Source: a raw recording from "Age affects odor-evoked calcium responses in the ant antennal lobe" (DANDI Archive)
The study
The authors image odour-evoked calcium signals in the antennal lobe of living clonal raider ants (Ooceraea biroi), about two weeks old (nurse-like) or two months old (forager-like), and ask whether odour coding differs between these ages. Ants were given five general odorants, two alarm pheromones or paraffin oil solvent; odours were at 3% or 48%.

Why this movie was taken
It is one recording of that collection, not chosen for what it shows. A 61-day-old worker receives 48% propionic acid, a general odorant, triggered from 2.4 to 7.4 s. GCaMP6s (brighter when calcium rises) is in Orco-positive olfactory sensory neurons, whose axons end in the glomeruli. Two-photon imaging, right antennal lobe; up is lateral, right anterior, though the picture may be rotated or mirrored. Top row: mean of 4 planes 25-70 µm deep; bottom: 4 planes 85-130 µm deep. Left: fluorescence; right: dF/F against the first 3 volumes (dark grey none, brighter a rise, black a fall). 40 volumes, 1.21 s apart, 0 to 47.18 s; 0.385 µm per pixel. Only 8 of 33 planes are used, so some glomeruli are missed. Planes are aligned in x and y only; depth motion can cause mottling or flicker, and bleaching is uncorrected.

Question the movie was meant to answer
Does fluorescence in the antennal lobe change around the odour, and if so where, when and for how long, as distinct from motion or bleaching?

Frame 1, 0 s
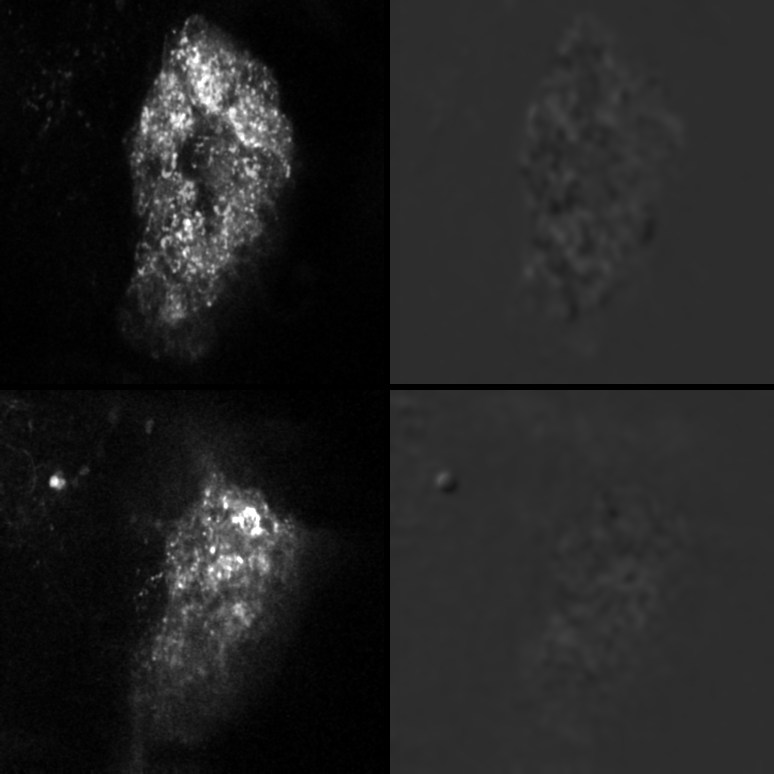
The olfactory sensory axons are at rest here, carrying only baseline calcium before the odour arrives. In insects, each sensory neuron of this class typically expresses one tuned odorant receptor together with the co-receptor Orco. Its axon runs from the antenna to the antennal lobe, where axons sharing a receptor converge on a glomerulus, a knot of synapses with projection neurons and local interneurons. Clonal raider ants have roughly 500 glomeruli. An odour that opens the receptor channels drives spikes, calcium enters the axon terminals, and GCaMP6s brightens in the glomeruli being driven.

The experiment asks which terminals 48% propionic acid recruits in this old, forager-like worker. In flies, small acids are detected largely by ionotropic receptors that do not need Orco, so a sparse response here would be plausible.

Resting GCaMP6s already outlines the lobe: axons and terminals form dense puncta in packed clusters around a dimmer core in the shallow planes, probably neuropil with few labelled axons. The deeper planes hold a few brighter clusters toward the lateral-anterior end, but resting brightness also reflects expression and axon density, not just activity. The dF/F shows only fine mottling with no glomerulus-sized rise, as expected since this volume belongs to the baseline.

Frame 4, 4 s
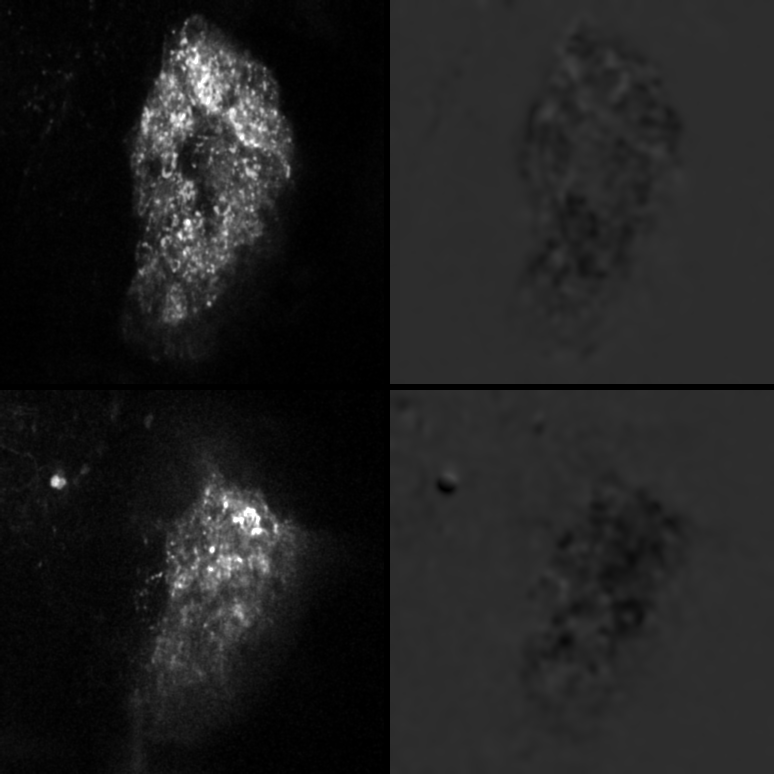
About 1.2 s after the odour trigger, no glomerulus has visibly switched on. The GCaMP6s signal instead falls across much of the deeper lobe, with a weaker, patchier fall toward the medial end of the shallow planes. The drop arrives in a single volume after little net change up to 2 s, which is too abrupt for bleaching alone.

The likeliest cause is the brain shifting in depth, perhaps because the ant moved as the odour arrived. The bright body outside the lobe darkens at the same moment with a lighter rim on one side, as a displaced object would, and the lobe's loss is mottled.

Real suppression remains possible: an odorant can silence spontaneous firing in some sensory neurons, and in flies GABA from local interneurons inhibits their terminals. A true inhibitory response should persist in the same glomeruli. Activation could also still follow, since odour delivery and GCaMP6s both add delay.

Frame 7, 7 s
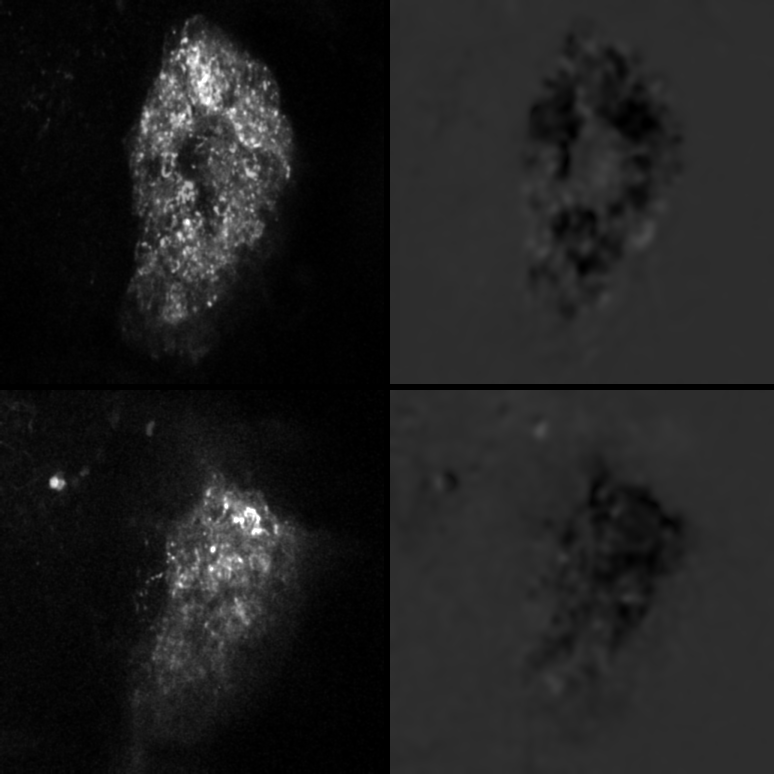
The sensory axon terminals are probably losing calcium while the odour is still on, as suppression would produce. In the shallow planes the GCaMP6s drop is still mild at 5 s, then deepens at 6 and 7 s in the same places: two lateral patches flanking the dim core and a medial cluster. By 7 s the anterior patch is about 23% below baseline and the posterior one about 16%, while the core itself barely changes. The deeper planes stay reduced, most strongly toward the lateral-anterior end.

Motion explains these patches less well than it explains the abrupt drop at 4 s. The bright body outside the lobe is back near its starting place, and the darkening puncta remain recognisable. In a second propionic acid trial of this ant the anterior patch has fallen by the same amount at this time, but with an alarm pheromone it has lost only about 6%. The deep loss is less specific.

Propionic acid might silence spontaneous firing in some Orco neurons, as odours that quieten constitutively active receptors do in flies (PMC5676773), or local interneurons might inhibit their terminals (PMC6416470). GCaMP6s decays slowly, which would suit the gradual fall. A small crescent-shaped rise at the anterior-medial edge from 6 s also appears with the alarm pheromone, so it is not specific to the acid and may be a displaced boundary.

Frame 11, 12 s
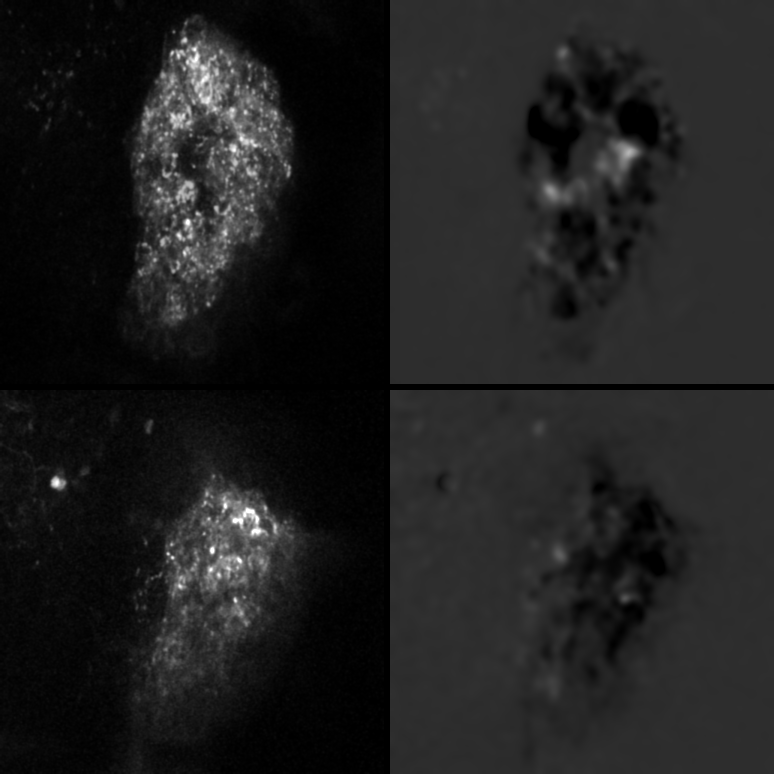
The antennal lobe is now split into opposite changes. In the shallow planes, the GCaMP6s losses flanking the core sharpen by 8 s into two compact, glomerulus-sized patches that stay dark through 12 s, past odour end; the anterior one is about 36% below baseline. From about 10 s, terminals next to the core brighten in two places, just medial to the anterior dark patch and on the core's posterior-medial side, and they strengthen to 12 s. A third, small spot brightens near the lobe's lateral tip at 10 s. The deeper lobe stays mostly reduced.

The losses look odour-driven. A second propionic acid trial of this ant darkens the same two patches over the same seconds, whereas its alarm pheromone trial leaves them only 10-15% or less below baseline. Sustained suppression of spontaneously active terminals fits; a movement the acid itself provokes could also repeat.

The rises are less certain. They start 1-2 s after the odour ends, as an off-response would, and in flies propionic acid lowers glomerular calcium and is sometimes followed by such a rise (PMC5960692). But the tip spot alone recurs at its place in the repeat; the two beside the core do not, and they border dark patches, as shifting tissue would. The earlier anterior-medial crescent has faded, so it was not a lasting response.

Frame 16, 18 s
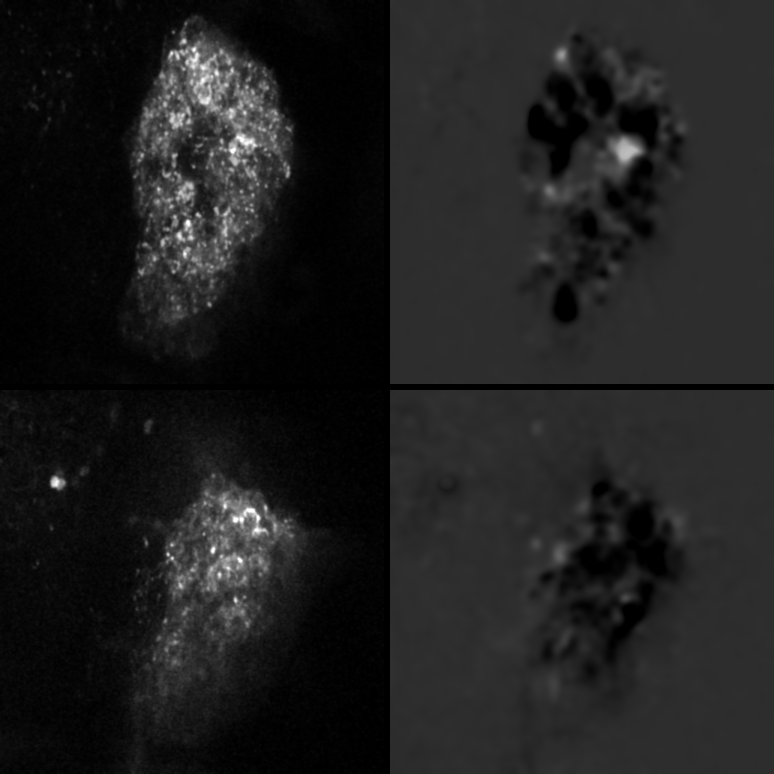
The anterior dark patch has passed its low point and its terminals are starting to regain calcium signal. It bottoms out about 40% below baseline near 15 s and is back to about 30% below by 18 s. The second acid trial of this ant follows the same course to this point, with a minimum near 16 s. A suppression that eases once the odour has cleared would give this timing. The posterior loss persists, joined by smaller ones between the pair and a sharper teardrop near the medial end; the between-patch and teardrop losses also recur in the repeat. The deeper lobe stays reduced.

The sensory terminals medial to the anterior patch keep gaining GCaMP6s signal, condensing into one compact spot that nearly doubles its starting brightness and is still creeping up at 18 s. A brighter cluster of puncta stands out there in the fluorescence itself. The rise posterior-medial to the core is weaker than at 12 s, so the two do not share one course, and the small lateral-tip spot holds.

If neural, the compact spot needs continuing calcium entry, perhaps from rebound firing, since GCaMP6s decay alone would not make it grow. However, it is absent at the same place in the repeat, so local displacement beside the dark patch remains at least as likely. Bleaching may add to the diffuse losses, but cannot brighten terminals.

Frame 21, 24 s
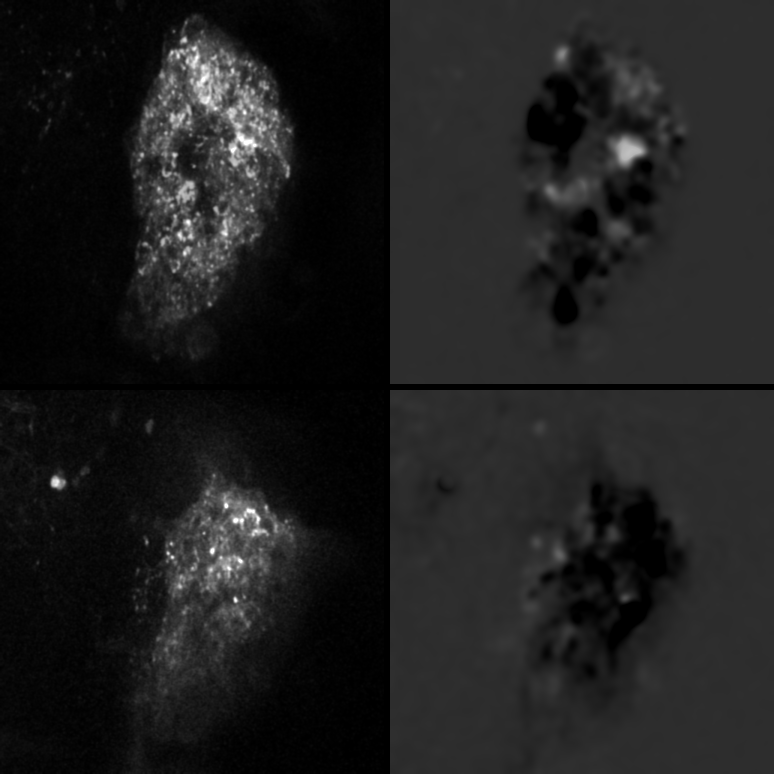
The terminals of the anterior patch recover, going from about 30% below baseline at 18 s to near baseline by 24 s, while the posterior loss and medial teardrop stay dark. In the second acid trial of this ant the same patch also climbs back, more slowly, and the posterior one again does not. Two glomerular territories with different recovery times would fit suppression of different receptor classes better than one shared drift. With the alarm pheromone neither patch goes through this dip and recovery.

Other changes look more like small movements. A ring flashes posterior-medial to the core for one volume at 19 s, and that rise is a band again by 21-24 s. A faint round profile, probably a glomerulus, becomes visible at the lobe's medial tip. Terminals near the anterior-medial margin brighten from about 19 s, by roughly a fifth at 22-24 s, and the lateral-anterior margin brightens mildly; neither rise occurs in the repeat.

The compact spot medial to the recovering patch holds at nearly twice its starting brightness, so it does not depend on that dark neighbour. The deeper terminals lose further GCaMP6s signal, most clearly toward the lateral-anterior end. They also dim steadily in the alarm pheromone trial, so this loss is probably largely bleaching or drift rather than a response to the acid.

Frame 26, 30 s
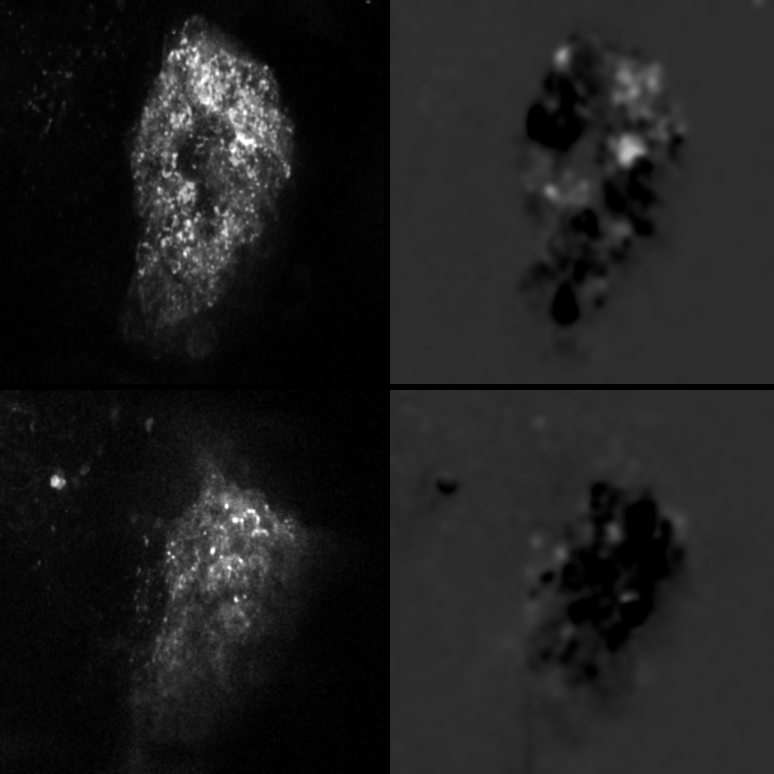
The anterior patch finishes its recovery, reaching baseline near 29 s and a few percent above it by 30 s, so the dip that began during the odour has lasted about 25 s there. That is long for GCaMP6s alone and would need slow clearance of the acid or slow recovery of the sensory neurons. The posterior loss and medial teardrop persist.

Terminals along the lateral-anterior margin brighten in a step at 25-27 s, from about a fifth to nearly a half above baseline, then hold. This comes about 18 s after the odour ended and has no counterpart in this ant's second acid trial, so it is not a dependable odour response. The compact anterior spot dims only slightly by 30 s.

The band posterior-medial to the core points to displacement. It sharpens into a small ring at 28-29 s, then breaks up in one volume at 30 s as neighbouring losses change shape and fine structure across the shallow lobe jumps. The glomerular profile beneath it is visible in the fluorescence from the start, so the ring is probably its axon-rich outline shifting slightly, rather than terminals switching on.

The deeper terminals remain strongly reduced, with bleaching a likely contributor. Displacement therefore accounts well for the ring, but less well for the smooth anterior recovery.

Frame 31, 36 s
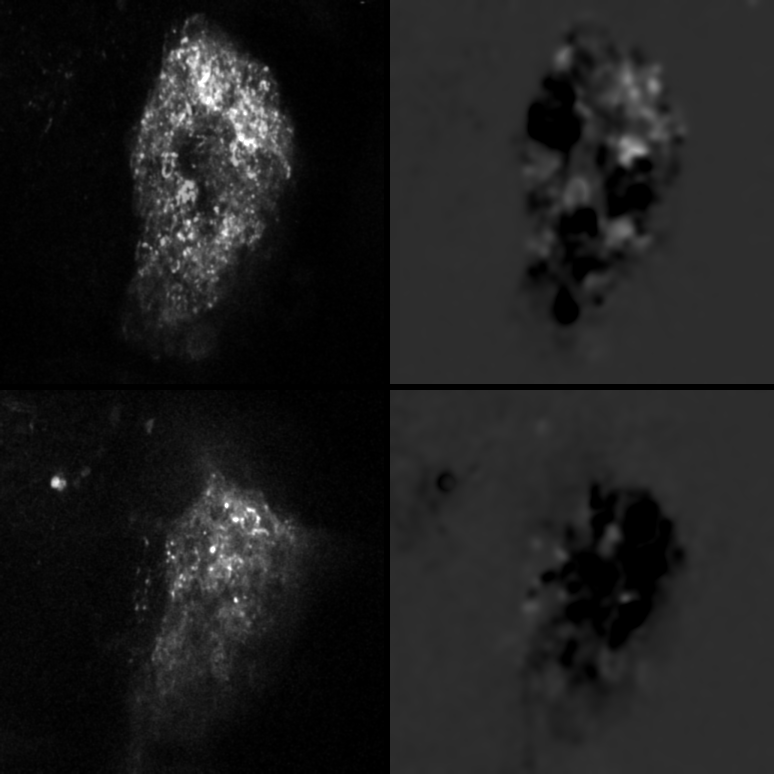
The anterior patch does not stop at baseline: its terminals climb to about 15% above it by 36 s, while the posterior loss stays about a third below and the medial teardrop about half below. The second acid trial of this ant shows the same persistent posterior and teardrop losses, with its anterior patch still just reaching baseline. Suppression with slow, glomerulus-specific recovery remains a fair reading of these repeated parts, and the overshoot could be a weak rebound.

The rises are less dependable. The compact anterior spot loses strength and becomes more ragged by 36 s. The terminals near the anterior-medial margin, already raised since before 24 s, creep to about 30% above baseline, and a similar rise stands just posterior to the core. None of these gains appears at its place in the repeat, so glomeruli moving slightly through the focal planes explain them at least as well as firing.

The rise posterior-medial to the core narrows into a small ring again, so its break-up at 30 s was temporary. A calcium rise would not readily make one ring form, break and re-form.

The deep reduction persists. The body outside the lobe again nearly realigns without restoring any of the losses, so sideways shift alone cannot explain them; in the deep planes bleaching and drift remain the simplest causes.

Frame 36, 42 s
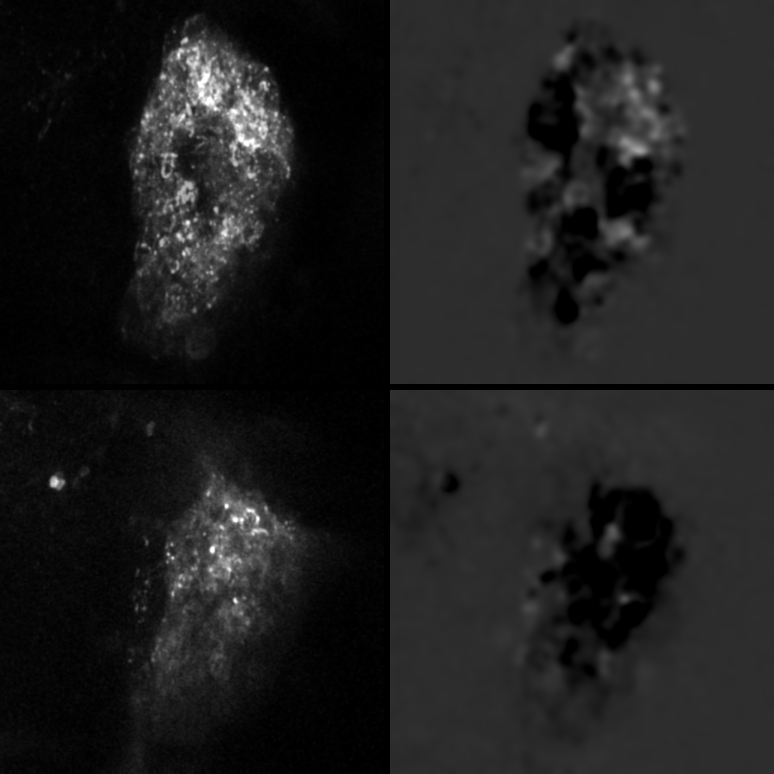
The sensory terminals show no new odour-like response 35 s after the odour ended; the lobe mostly holds its pattern until 40 s, then several regions change together by 41 s. The ring posterior-medial to the core blurs, and the compact anterior spot drops sharply and merges into a broader rise across the lateral-anterior terminals. The deep losses join up at the lateral-anterior end. The body outside the lobe darkens more, and fine fibres outside the shallow lobe become clearer by 42 s. Fine structure across the shallow lobe changes more in this one volume than in any other, so the shared step is another small brain shift, probably in depth, rather than a wave of calcium.

The broad rise beneath that step is older and smoother. The anterior patch that went dark during the odour is now about 20% above baseline, with the bright terminals of its glomerulus back in view. A slow rebound from suppression could do this, as could drift toward a brighter level.

Shallow gain over deep loss is not by itself evidence that axons moved between the two depth ranges. The deep lateral-anterior terminals fade almost as much in this ant's alarm pheromone trial, where the shallow lobe gains nothing above them; bleaching is a likely shared cause. The medial teardrop and the anterior-medial rise barely change, so any shift is small or uneven.

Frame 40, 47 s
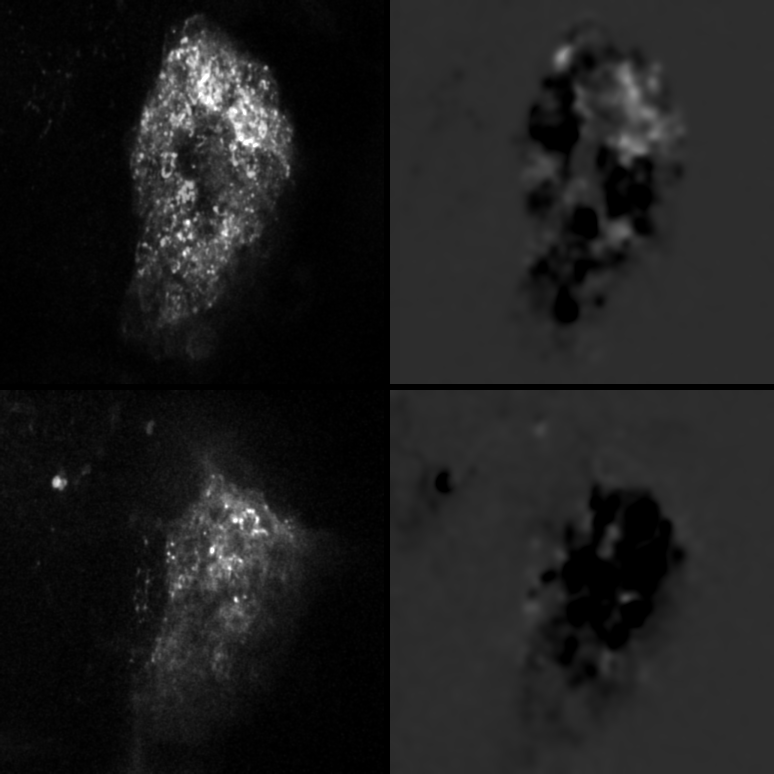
The sensory terminals end the recording without returning to their baseline pattern, and nothing in the last 5 s looks like a response to the odour, which stopped 40 s earlier. The lateral-anterior rise stays broad, with the formerly dark anterior patch about 24% above baseline. The small spot near the lateral tip, raised since 10 s, fluctuates and brightens again by 47 s. The rise near the anterior-medial margin weakens slightly while the one just posterior to the core stays strong. The medial teardrop, posterior patch and deep losses persist. Outside the lobe, the bright body shifts by nearly 1 µm between 42 and 47 s, so the brain is still moving slightly.

Across the movie, no glomerulus brightened promptly with propionic acid and then decayed. The clearest odour-linked change is a loss: shallow patches flanking the core dimmed from 5-7 s, and the anterior one reached its minimum near 15 s, recovered by 29 s and then overshot. This ant's second acid trial repeats the dip, the recovery and the lasting teardrop; its alarm pheromone trial does not. Odour-driven suppression of Orco terminals is therefore more likely than random drift, though a movement provoked by the acid is not excluded. The other late rises and the deep fading carry no such support, and responses in unsampled planes could be missed.

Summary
Orco-positive sensory neurons carry odour information from the antenna to glomeruli, where calcium enters their terminals during firing and brightens GCaMP6s. At 0 s the terminals showed only resting signal, densest around a dim core. At 4 s, soon after the propionic acid trigger, signal fell across the deeper lobe. By 6-7 s shallow terminals flanking the core had dimmed into two patches, while the core barely changed. The anterior patch fell about 40% by 15 s, recovered to baseline by 29 s and ended about 24% above it. The posterior patch and a medial teardrop stayed dark to 47 s. A second acid trial of the same ant reproduced these shallow losses and the anterior recovery; its alarm pheromone trial did not. Odour-driven suppression, with slow recovery, is therefore the best reading of the shallow losses. A compact anterior group brightened from 10 s, stayed near twice its baseline from 15 to 30 s and then faded, but did not recur in the repeat. It and a ring outline that formed, broke and re-formed probably reflect small tissue shifts. No glomerulus brightened promptly and then decayed. Deep signal ended about 27% down and also faded steadily with the alarm pheromone, so bleaching or drift probably dominates there.

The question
Fluorescence does change around the odour, and the main change is a decrease. In the shallow planes it begins during the odour (5-7 s), deepens to about 15 s and lasts roughly 25 s in the anterior patch, or to the end of the recording in the posterior patch and teardrop. Its repetition in the same places with the same odour, but not with the alarm pheromone, separates it from random motion and bleaching. It does not exclude a brain movement that the acid itself provokes, and there was no solvent trial to compare. In flies, propionic acid likewise lowers calcium in some glomeruli, sometimes followed by an off-response (PMC5960692). The abrupt deep drop at 4 s coincided with a shift of the body outside the lobe and is weaker evidence. Late rises lack support from the repeat, except a small spot near the lateral tip from 10 s. No clear excitatory response is visible in the sampled planes. A young ant given 3-hexanone brightened its deep lobe by over 80% within about 7 s of the trigger, so strong excitation is detectable by this method; weak or unsampled responses cannot be excluded. Two other old ants given the acid moved too much, even before the odour, to settle the matter.

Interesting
1. *One glomerulus-sized patch goes dark, recovers and overshoots, while another stays dark (6-47 s).* Different receptor classes may be silenced for different times by the acid, directly or through local inhibition. I am moderately confident of the losses because they repeat, less so of the overshoot, which was 24% here and 8% in the repeat. Solvent trials with a calcium-insensitive reference fluorophore would test movement; GABA-receptor block and recordings from antennal neurons would then separate the two mechanisms.

2. *Some terminals form rings (0-47 s).* Orco axons may occupy glomerular rims, leaving the centres to projection-neuron or interneuron branches. I am moderately confident of the rings, which are present at rest, less so of their makeup. Fixed tissue co-stained for Orco axons, synapses and projection neurons would show it. The dim core could be mapped the same way.

3. *Beaded profiles lie outside the deep lobe, along its posterior side (0-47 s).* They could be labelled axons travelling to or beyond the lobe, or autofluorescent structures such as tracheae. Confidence is low. Tracing them in full-depth stacks, with unlabelled ants as controls, would distinguish these, and odour trials would show whether they carry calcium signals.

